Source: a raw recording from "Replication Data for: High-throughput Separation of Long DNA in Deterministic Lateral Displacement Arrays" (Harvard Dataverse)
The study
The authors pump purified, dye-stained DNA of different lengths through PDMS micropillar arrays (deterministic lateral displacement) and record its sideways position at inlet and outlet while varying flow speed and concentration. There are no cells or enzymes; transport is passive.

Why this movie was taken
It is one of a series on phage lambda DNA (48.5 kbp) at a low and a high concentration over several pressures. This is the low concentration, 6 µg/mL (below overlap), at 1000 mbar, mean gap speed about 8400 µm/s, in 5x TE with 3% beta-mercaptoethanol and Pluronic. View: array outlet. Sample was fed in along one side beside DNA-free buffer; which side of the image that is is not stated. Flow is inferred to run bottom to top. Grey is widefield fluorescence of YOYO-stained DNA; pillars are unstained (pitch about 18 µm, gaps 2.8 µm, row shift 1/50). 10x, 1.6 µm/pixel; 197 consecutive frames, 101.7 ms apart, 0 to 19.94 s, exposure 100 ms. When flow started is unknown. At the mean gap speed, DNA would travel about 0.8 mm per exposure, so moving molecules are blurred and pattern motion may be aliased. Contrast is fixed, gamma 0.7.

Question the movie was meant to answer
Where across the array width does the DNA leave at this speed and concentration, and is the stream steady over time?

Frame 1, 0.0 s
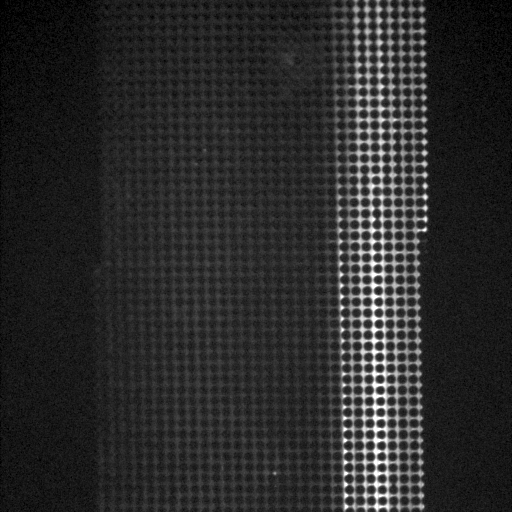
Stained lambda DNA is being carried passively through a forest of pillars. At rest each 48.5-kbp molecule is a loose coil roughly 1 µm across. In deterministic lateral displacement, an object that is large relative to the gap is bumped along the tilted pillar columns, while a smaller or more compliant one zigzags with the mean flow. By the usual rigid-sphere rule, 2.8 µm gaps shifted 1/50 per row switch modes near 0.6 µm, so a resting coil should bump. At 8400 µm/s, though, shear probably stretches the coils much faster than they can relax, and their effective size becomes uncertain. The recording tests where they exit and whether that position holds.

The DNA already leaves as a band about seven or eight columns wide, roughly a quarter of the array, against one sidewall. YOYO signal fills the open spaces around the dark pillars and peaks in a lane inside the band. The inner border is sharp upstream, where it follows a slightly tilted pillar column, and softens downstream. The remaining columns hold only faint signal, perhaps sparse DNA or background. Because the feed side is unknown, this position alone cannot show whether the DNA was displaced, and the 100 ms exposure averages over individual molecules. Steadiness must come from later frames.

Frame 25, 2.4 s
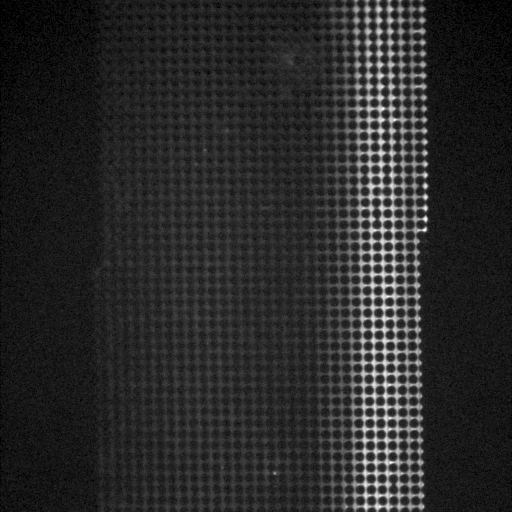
The DNA still leaves against the same sidewall, but the stream is not steady in detail. Molecules in the bright core should cross this view in a few tenths of a second, so each change reflects newly arriving DNA on altered paths rather than the same coils drifting. The sharp, column-following inner border was transient: it blurred within a second, partly re-formed around 2 s, and is now graded along the whole view, with a dim skirt a few columns into the neighbouring buffer. The brightest lane also breaks up and returns, and is now spread over several columns, so molecules are being shared among lanes differently.

This back-and-forth without net drift argues against simple diffusion, which is far too slow for such large coils. Stretched DNA storing elastic stress and perturbing the flow around pillars is a plausible cause, though weaker when dilute; fluctuating feed or pressure remains possible. Aliasing prevents reading a rhythm. The far columns stay faint.

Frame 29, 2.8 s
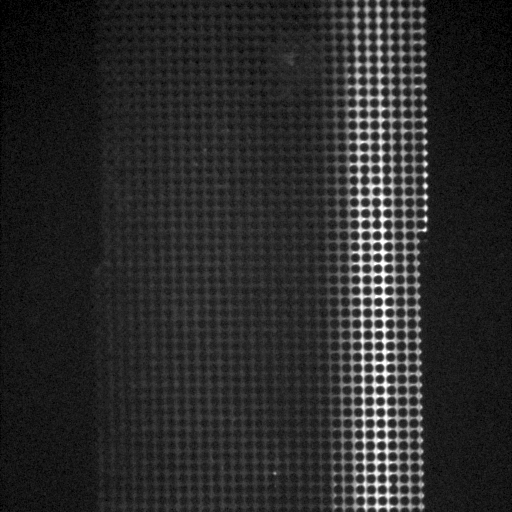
A new, denser pulse of DNA enters from upstream and sweeps through the stream. YOYO signal rises first in the upstream part of the band, around 2.5–2.6 s, and the brighter stretch then lengthens downstream until it fills most of the view. Matching the load in each lane between upstream and downstream rows gives a speed near 4 mm/s around this pulse. That is roughly half the 8400 µm/s gap speed, as expected for fluid that slows in the wide spaces between gaps, so this fits DNA riding with the flow and supports the inferred flow direction.

The pulse is laterally uneven. DNA gathers in the inner and central lanes while those at the wall change little, and the bright edge shifts about one column toward the buffer. The inner border sharpens along a pillar column as the front passes, then softens again behind it in the middle of the view. Because the pulse arrives already formed, its cause probably lies upstream: elastic, DNA-driven flow fluctuations or an uneven feed. A uniform surge in feed concentration alone would not explain the lane-selective gain.

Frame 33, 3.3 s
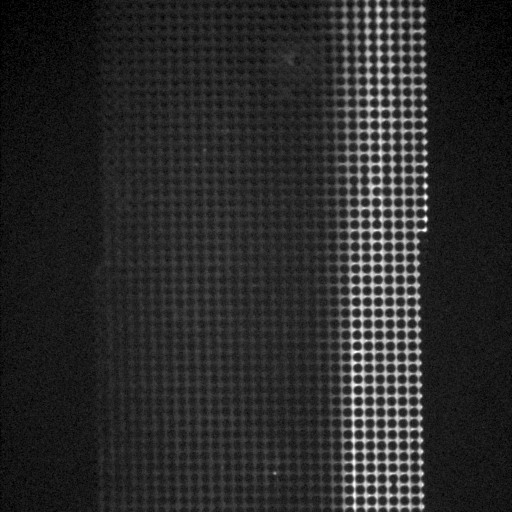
The pulse's concentrated core passes and the DNA behind it is spread more evenly over the lanes. By 3.0–3.1 s a dim shoulder of DNA with a sharp outer edge has spread one or two columns into the buffer, appearing upstream first and then along the middle of the view. From 3.2 s the central lanes dim, again most clearly upstream. By 3.3 s the upstream half carries nearly uniform signal from the wall to a crisp inner border, where the innermost full lane is now the brightest. Downstream, a weakened central peak and a soft skirt remain, probably the older pattern still being flushed out.

Lanes near the wall brighten as the core fades, so this looks like re-sharing of molecules among lanes rather than simply less DNA arriving. Diffusion could not move coils across columns in half a second. Stress from stretched DNA deflecting the flow upstream remains plausible, as does an unstable feed boundary. The exit side holds, but the distribution within the stream does not.

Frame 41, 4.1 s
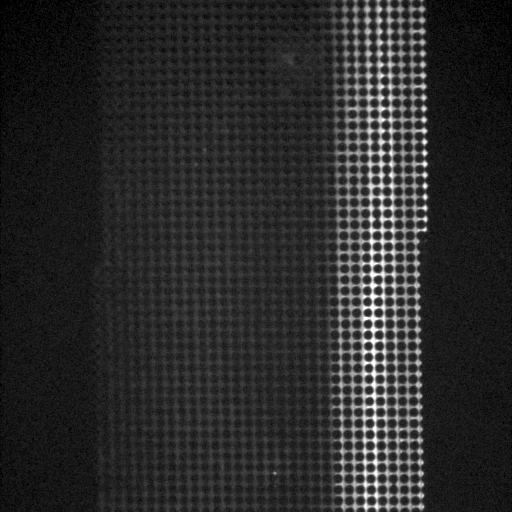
The DNA re-concentrates into a narrow core, undoing the even spread seen at 3.3 s. The gathering begins off-centre: by 3.6–3.7 s newly arriving molecules favour a lane two or three columns from the wall, upstream first. By 4.0 s a brighter core has entered further inward, in the central lanes, and by 4.1 s it runs through most of the view. Lanes on both sides of it, including those near the wall, dim, so molecules are again being redistributed, although a change in total supply is not excluded.

The core is flanked by a dimmer, nearly flat shoulder whose crisp outer edge lies about one column further into the buffer. Such stepped levels suggest that lanes travel side by side here with little mixing, and that their DNA loads were set upstream. A core recurring after the 2.8 s pulse favours repeated fluctuation over a start-up transient. Elastic flow disturbance or a wavering feed could each cause it; the exit side remains unchanged.

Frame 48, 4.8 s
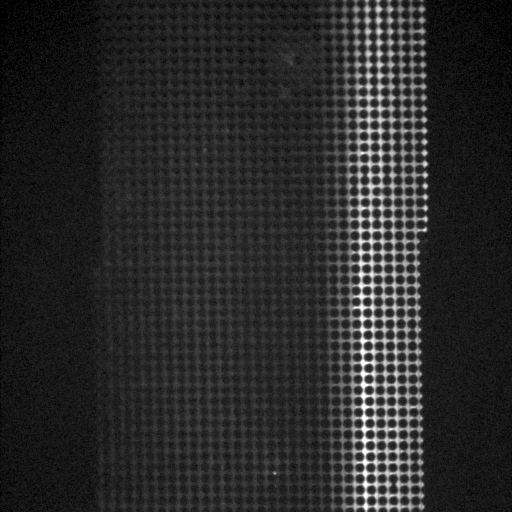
The DNA stream draws in toward its sidewall and rebuilds a steep inner border, now with its heaviest load in the border lane rather than mid-stream. First the stepped pattern dissolves: by 4.3–4.5 s the crisp shoulder beside the buffer has faded into a graded skirt, and the core spreads over three or four lanes. Then, from about 4.6 s, DNA arrives with a sharp edge about two columns nearer the wall. This begins upstream and advances through mid-view by 4.7–4.8 s. Downstream lanes still carry the broader, older pattern.

The innermost full lane also became brightest at 3.3 s, so edge loading recurs, though at a different column. Molecules may gather where sideways displacement weakens at the flow boundary, but a shifting feed interface upstream would look similar. A dim skirt persists outside the edge, so some DNA still strays into the buffer. The exit side holds; the stream's width and peak do not.

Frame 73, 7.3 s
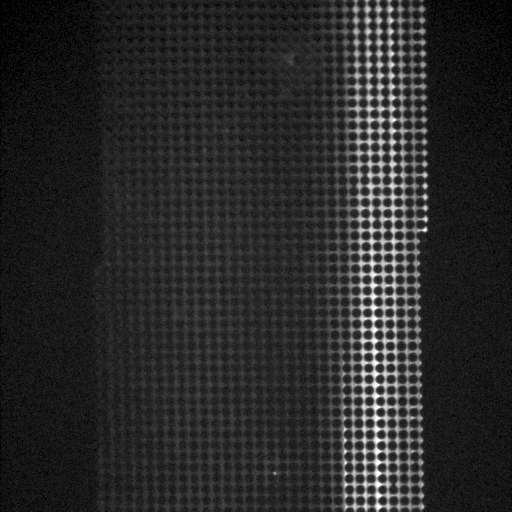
The stream keeps re-sharing its DNA among the same lanes, returning to familiar arrangements rather than settling. The border-loaded state at 4.8 s is short-lived: by 5.2 s the heaviest load lies about two lanes nearer the wall and the inner border has softened. By 6.5 s much of the mid-view and upstream band carries a broad, nearly even load, and at 6.9 s the inner lanes gain while those at the wall dim.

By 7.3 s a central core has returned, flanked upstream by a dimmer shoulder with a crisp outer edge about two columns beyond the 4.8 s border lane. Downstream the border is still graded, so the new edge is probably just arriving. This repeats the stepped pattern of 4.1 s, favouring recurrent switching over start-up settling. DNA can occupy only the spaces between pillars, so edges must align with columns; the alignment alone does not show that the array steers the stream. Elastic flow disturbance or a wavering feed could drive the switching. The exit side has not moved.

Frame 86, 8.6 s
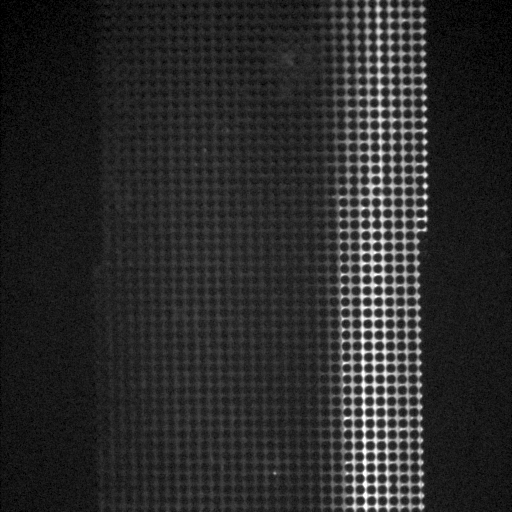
The DNA goes through another round of the same switching. The crisp-edged shoulder that was entering upstream at 7.3 s nears mid-view by 7.5 s, dimmer than when it entered, supporting the guess that it was arriving with the flow. The central core then broadens and fades, and by 7.9 s the lanes carry a dimmer, nearly even load. From 8.2 to 8.4 s, DNA regathers in lanes nearer the wall, leaving a graded skirt toward the buffer.

By 8.6 s the stepped pattern is back: a broad core of two or three lanes, with a sharp-edged shoulder from upstream to just past mid-view. Downstream, a narrow core and soft skirt remain, probably from the preceding state. At the extreme upstream end the border is already softening, so the sharp edge looks like a short-lived packet.

Such brief, recurring states at nearly the same columns suggest intermittent upstream switching. The shoulder lane loses DNA along the view, however, so the array does not simply preserve lane loads as they pass. Elastic disturbance and wavering feed remain unseparated. The exit side holds.

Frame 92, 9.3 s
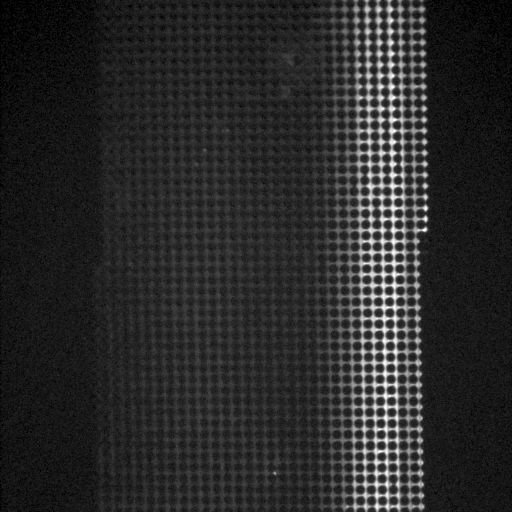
The DNA leaves the stepped pattern and settles briefly into a central core with a graded border. The crisp-edged shoulder proves short-lived, as suspected at 8.6 s: by 8.7 s a soft border has replaced it through the upstream part of the view, and by 8.9 s the sharp edge is lost from mid-view too. Newly arriving molecules favour lanes nearer the wall, with one bright lane at 8.9 s and two separate ones at 9.0 s. From 9.1 to 9.3 s these merge into a core of three or four lanes, about one lane closer to the wall than before, while the former shoulder fades to a dim skirt reaching several columns into the buffer.

By 9.3 s this profile is similar along most of the view, so the upstream distribution probably held for about one transit, roughly 0.2 s for a view 0.8 mm long at 4 mm/s. That fits intermittent switching with short quiet spells, but does not separate elastic disturbance from a wavering feed. The exit side holds.

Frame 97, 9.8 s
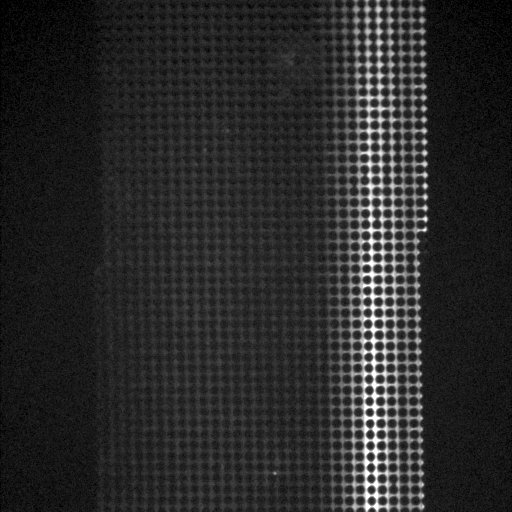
The central core at 9.3 s does not last: the stream first evens out, then DNA re-concentrates about one lane closer to the buffer. By 9.5 s upstream molecules are spread over more lanes at lower density. From 9.6 s a denser core enters off-centre, and by 9.8 s two heavily loaded lanes run through the upstream half. Wall-side lanes are now less loaded than the core, while the outer skirt changes little, so the DNA is being gathered within the band more than the whole band is shifting.

The re-concentration appears upstream first and spreads downstream, again matching transport with the flow. It builds over two or three frames, longer than the roughly 0.2 s that DNA needs to cross the view, so the upstream source itself was strengthening while its DNA passed.

A cycle of spreading and refocusing in half a second again points to intermittent upstream redistribution, probably elastic disturbance or a wavering feed. The exit side holds.

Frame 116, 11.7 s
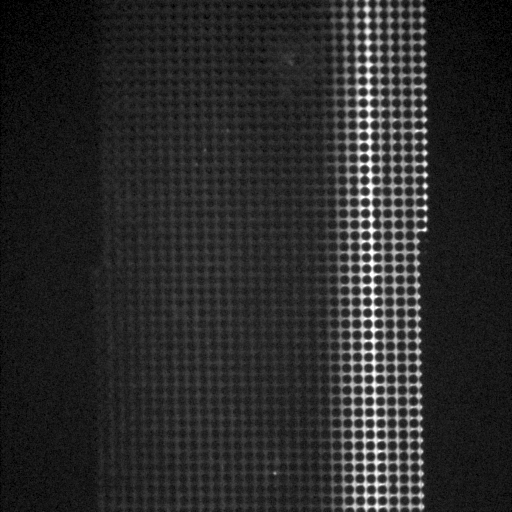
The DNA goes through another cycle of spreading and refocusing. The two-lane core narrows by 10.1 s. By 10.4 s a steep inner border enters at the upstream end while the load still peaks centrally, and by 10.6–10.7 s the load is shared more evenly through the upstream half and mid-view. DNA then regathers into a core that is strongest at 11.4 s, with a dim skirt outside. By 11.7 s that core persists downstream as one dominant lane, while a broader load enters upstream. The changes still arrive with the flow, so upstream switching remains likely, from elastic disturbance or a wavering feed.

The array adds a clue about displacement. Columns tilt away from the loaded sidewall going downstream, so fully bumped DNA should move inward with them and leave new wall lanes empty. Instead the lane opening at the wall step carries DNA at once, and the band's average profile slips about three-quarters of a lane toward the wall relative to the columns over 38 rows, just what straight, undisplaced transport predicts. If the inferred flow direction is right, most molecules here are therefore following the mean flow, probably because stretching or disturbed flow defeats bumping. The exit side holds.

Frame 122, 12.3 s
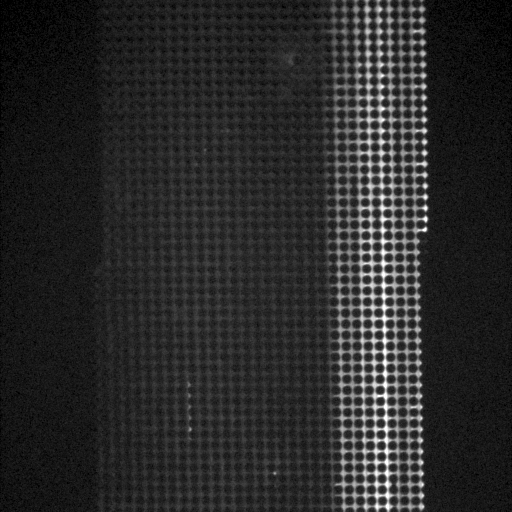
The dominant lane at 11.7 s gives way to a shared load, then to a new core nearer the wall. The broad load reaches mid-view by 11.9–12.0 s, with DNA spread over three or four lanes. From 12.1 s a flatter shoulder with a crisp outer edge enters upstream, and by 12.3 s the strongest lane, from the upstream end to mid-view, lies about one lane closer to the wall. Downstream lanes dim and still hold a graded skirt. Familiar profiles thus recur without the exit side changing.

A bright body in the buffer gives a clearer flow marker. It enters at the upstream end around 12.0 s, creeps at only about 0.3–0.5 mm/s until 12.2 s, then leaves a trail of spots one pillar pitch apart at 12.3 s, at about 1 mm/s. It keeps to one tilted lane, so it is probably one object. This supports the inferred flow direction. Spots one pitch apart are expected wherever an object slows in the wide spaces, but a creep this much slower than the DNA suggests a clump or other particle dragging on the pillars or channel walls. It also shows that stray material travels far outside the main stream.

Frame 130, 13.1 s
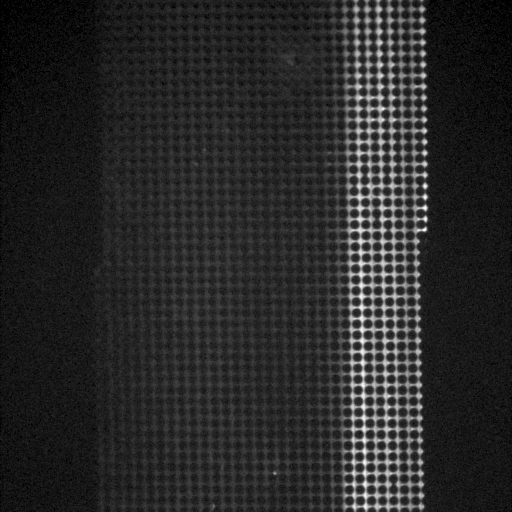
The DNA draws in by one to two columns and returns to the border-loaded state last seen clearly at 4.8 s. The crisp shoulder and wall-side lane of 12.3 s give way by 12.6–12.7 s to a central core with a graded skirt. That core then spreads over several lanes. From 12.8 s DNA arrives with a steeper inner border, upstream first, and by 13.1 s the innermost full lane is the most heavily loaded, from the upstream end to past mid-view, with fairly even lanes behind it. Farther downstream the broader load remains. Recurrence of this edge loading favours repeated upstream switching, by elastic disturbance or a wavering feed.

The stray body in the buffer speeds up: its trail covers about a quarter of the view at 12.4 s, roughly 2 mm/s, and over two-fifths at 12.5 s, about 3.6 mm/s, before it leaves the downstream end. It keeps to one tilted lane for some 44 rows, unlike the DNA stream, so it may be large or stiff enough to be bumped. Its final speed is close to that of the DNA patterns. The exit side holds.

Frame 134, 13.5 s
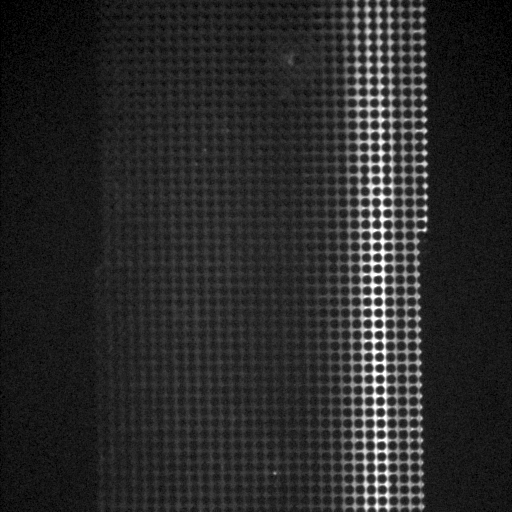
The border-loaded state lasts only about a tenth of a second more before the DNA gathers into a strong, narrow core. By 13.2 s newly arriving molecules are shared more evenly among lanes. From 13.3 s two or three heavily loaded lanes enter upstream, and by 13.5 s two dominant lanes, about one to two nearer the wall than the 13.1 s border lane, run through most of the view. The former border lane and the wall-side lanes dim while the core brightens, and a graded skirt reaches into the buffer, so redistribution explains this better than extra supply alone. The downstream end still carries the broader load.

A faint object in the buffer enters at 13.1 s and leaves end-to-end streaks in one tilted lane at 13.2 and 13.3 s, at about 2.5 and then 3.1 mm/s. If it is one object, this confirms the flow direction and gives a speed slightly below that of the DNA patterns. Upstream switching, by elastic disturbance or a wavering feed, remains likely; the exit side holds.

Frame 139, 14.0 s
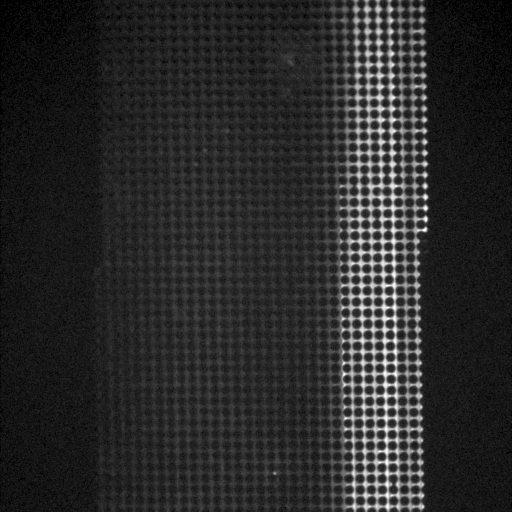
The strong core persists only briefly, then the DNA spreads across the band and builds a crisp border against the buffer. At 13.6 s molecules still crowd two or three lanes, and at the upstream end the load shifts about one lane toward the buffer. By 13.7 s newly arriving DNA covers more lanes. From 13.8 s a nearly even load with a steep edge enters upstream, reaching past mid-view by 13.9 s and almost two-thirds of the view by 14.0 s. Its outermost lane brightens while the skirt beyond it dims and the former core weakens, so DNA is drawn from both sides, with the main peak now about two lanes nearer the wall. Farther downstream the graded border remains.

The edge follows one tilted column but weakens along it, as expected if DNA reaches the view with a boundary set upstream and then leaks from the border lane. It is already softening at the extreme upstream end, suggesting another short packet. Spots pinned in the buffer stay put, so the array itself is not moving. Elastic disturbance and wavering feed remain unseparated; the exit side holds.

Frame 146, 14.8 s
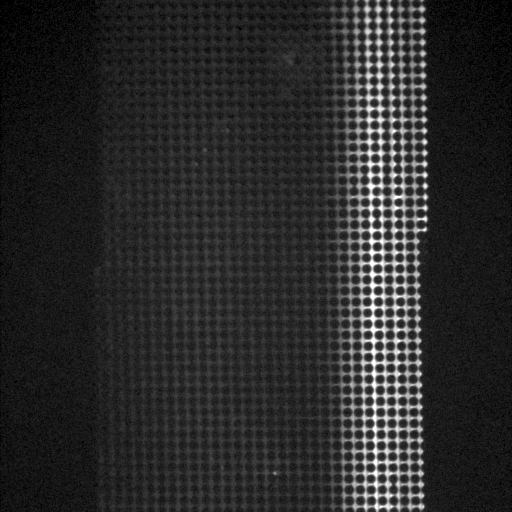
The DNA loses its crisp border and regathers into a core that then persists for longer than most. As suspected at 14.0 s, the sharp edge is short-lived: by 14.1 s it has softened upstream, by 14.2 s only a few spots remain near mid-view, and by 14.4 s a graded skirt has replaced it. Meanwhile a dominant central lane enters upstream at 14.1–14.2 s and runs through most of the view by 14.4 s. It stays within about one lane to 14.8 s with two or three loaded neighbours, so the upstream distribution probably held for about two 0.2 s transits.

The edge's downstream end did not clearly advance between 14.0 and 14.1 s, although the flow should have carried it about half the view. It was therefore fading as it travelled. Because DNA on average runs straight while the columns tilt, about a fiftieth of a lane's load should pass to its wall-side neighbour at every row, which would empty a border lane over roughly one view length. Elastic disturbance and a wavering feed both remain possible causes of the switching; the exit side holds.

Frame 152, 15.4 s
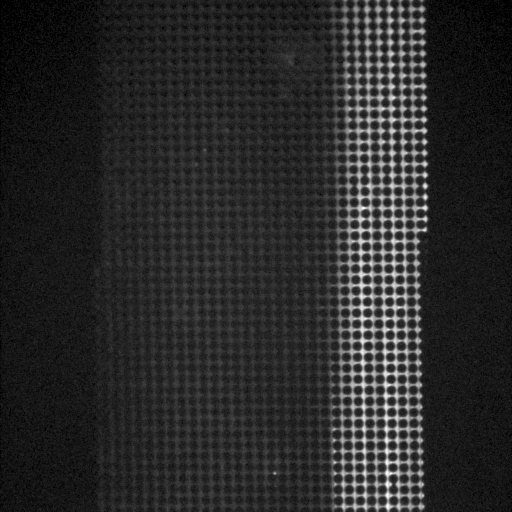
The long-held core breaks up and the DNA spreads into a broad, more even load, continuing the spread-and-refocus cycle. At 14.9 s the heaviest lane upstream lies about one lane nearer the wall, and by 15.0 s several lanes share the load. A single dominant lane returns at 15.1 s, but from 15.2 s the peak falls and neighbouring lanes converge. By 15.4 s this flatter profile reaches the downstream end. Molecules are probably being re-shared among lanes, although a brief drop in supply could also contribute to the dimmer core.

A new change is already arriving: over roughly the most upstream third, a crisp-edged shoulder extends about one column further into the buffer, while one lane about three columns from the wall gains DNA. Wider spread and local focusing can therefore arrive together, so the whole band is not simply shifting sideways. That fits upstream disturbance acting unevenly across lanes, elastic or feed-driven. The exit side holds.

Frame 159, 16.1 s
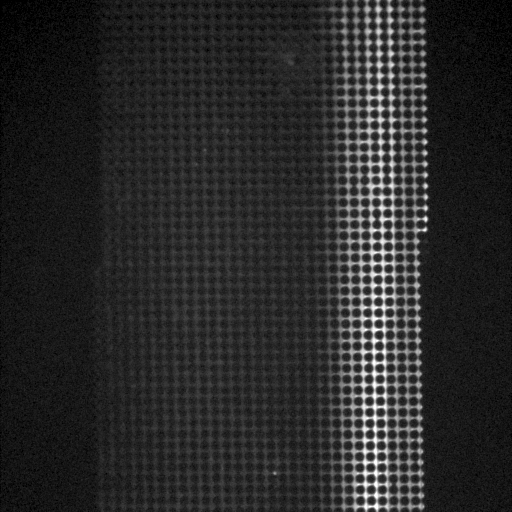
The DNA abandons the mixed pattern of 15.4 s and gathers into one of its stronger central cores. The crisp shoulder never crosses the view: it extends somewhat further downstream by 15.5 s, softens by 15.6 s and becomes a graded skirt by 15.7 s, with a weaker shoulder returning briefly upstream at 15.9–16.0 s. As at 14.1 s, lane loads change during transit; straight-running DNA leaving the tilted border lane would produce this.

From 15.6 to 15.7 s newly arriving molecules favour about three central lanes, upstream first, and by 15.9 s this core runs through nearly the whole view. It then sharpens upstream, where by 16.1 s two or three heavily loaded lanes lie about one lane nearer the buffer than at 15.9 s. Lanes near the wall dim at the same time, so molecules are probably being redistributed inward, though extra supply could add to the core. Elastic disturbance and a wavering feed remain unseparated; the exit side holds.

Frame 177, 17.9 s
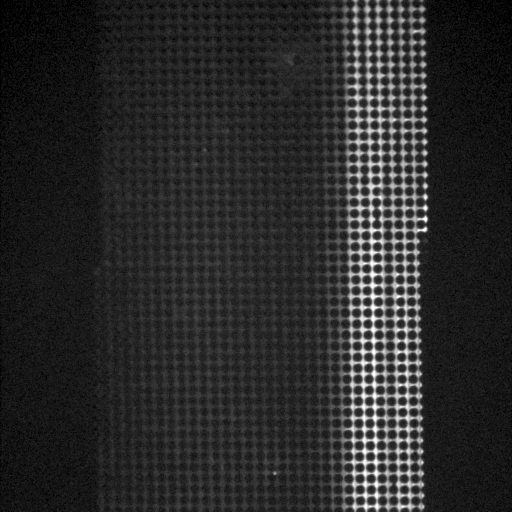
The DNA gives up its strong core and settles into a broad, well-filled band with a crisp border against the buffer. The core first narrows to essentially one dominant lane at 16.4 s. A short border-loaded packet appears upstream at 16.7 s, but by 17.0 s the border is graded again and the dominant lane lies nearer the wall. A core of several lanes returns at 17.3 s. By 17.6 s a steep-edged, more evenly loaded stretch fills the upstream half, and by 17.9 s it occupies nearly the whole view.

Compared with 16.1 s, the outer skirt is thinner and the lanes near the wall are brighter, so molecules have probably been redistributed outward from the core, although extra supply could contribute. The border survives the passage, but not in one lane: its outermost lane is well filled upstream and about a third emptier downstream, where the steep step lies one column nearer the wall. That fits a stream running straight across tilted columns, fed by an upstream distribution that held longer than usual. Elastic disturbance and a wavering feed remain unseparated; the exit side holds.

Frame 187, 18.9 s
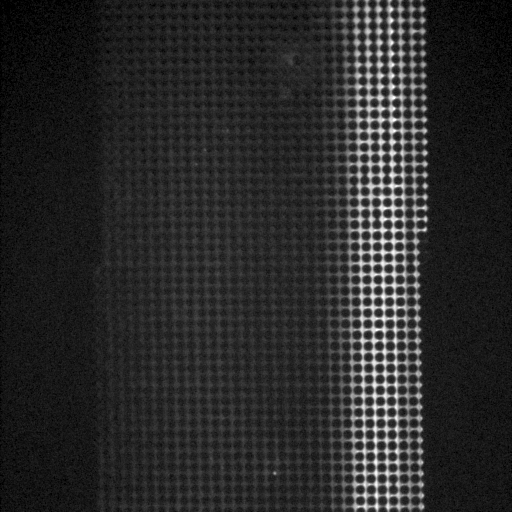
The DNA loses the broad, crisp-edged load of 17.9 s and, after another round of re-sharing, gathers into a core of three or four lanes. By 18.1 s the border is already graded through much of the upstream half, and by 18.2 s newly arriving molecules favour lanes nearer the wall. At that moment a sharp-edged shoulder enters at the extreme upstream end, reaching one or two columns into the buffer. By 18.4 s only a dim, softer trace remains near mid-view, so this short packet probably also loses its border load in transit, as at 14.1 and 15.5 s.

By 18.6 s the load is flatter, with one heavier lane near the wall. From 18.7 to 18.9 s the central lanes gain relative to both the wall lanes and the outer skirt, leaving the steep part of the border about one column nearer the wall than at 17.9 s. Continued switching this late shows no settling, but still cannot separate elastic disturbance from a wavering feed. The exit side holds.

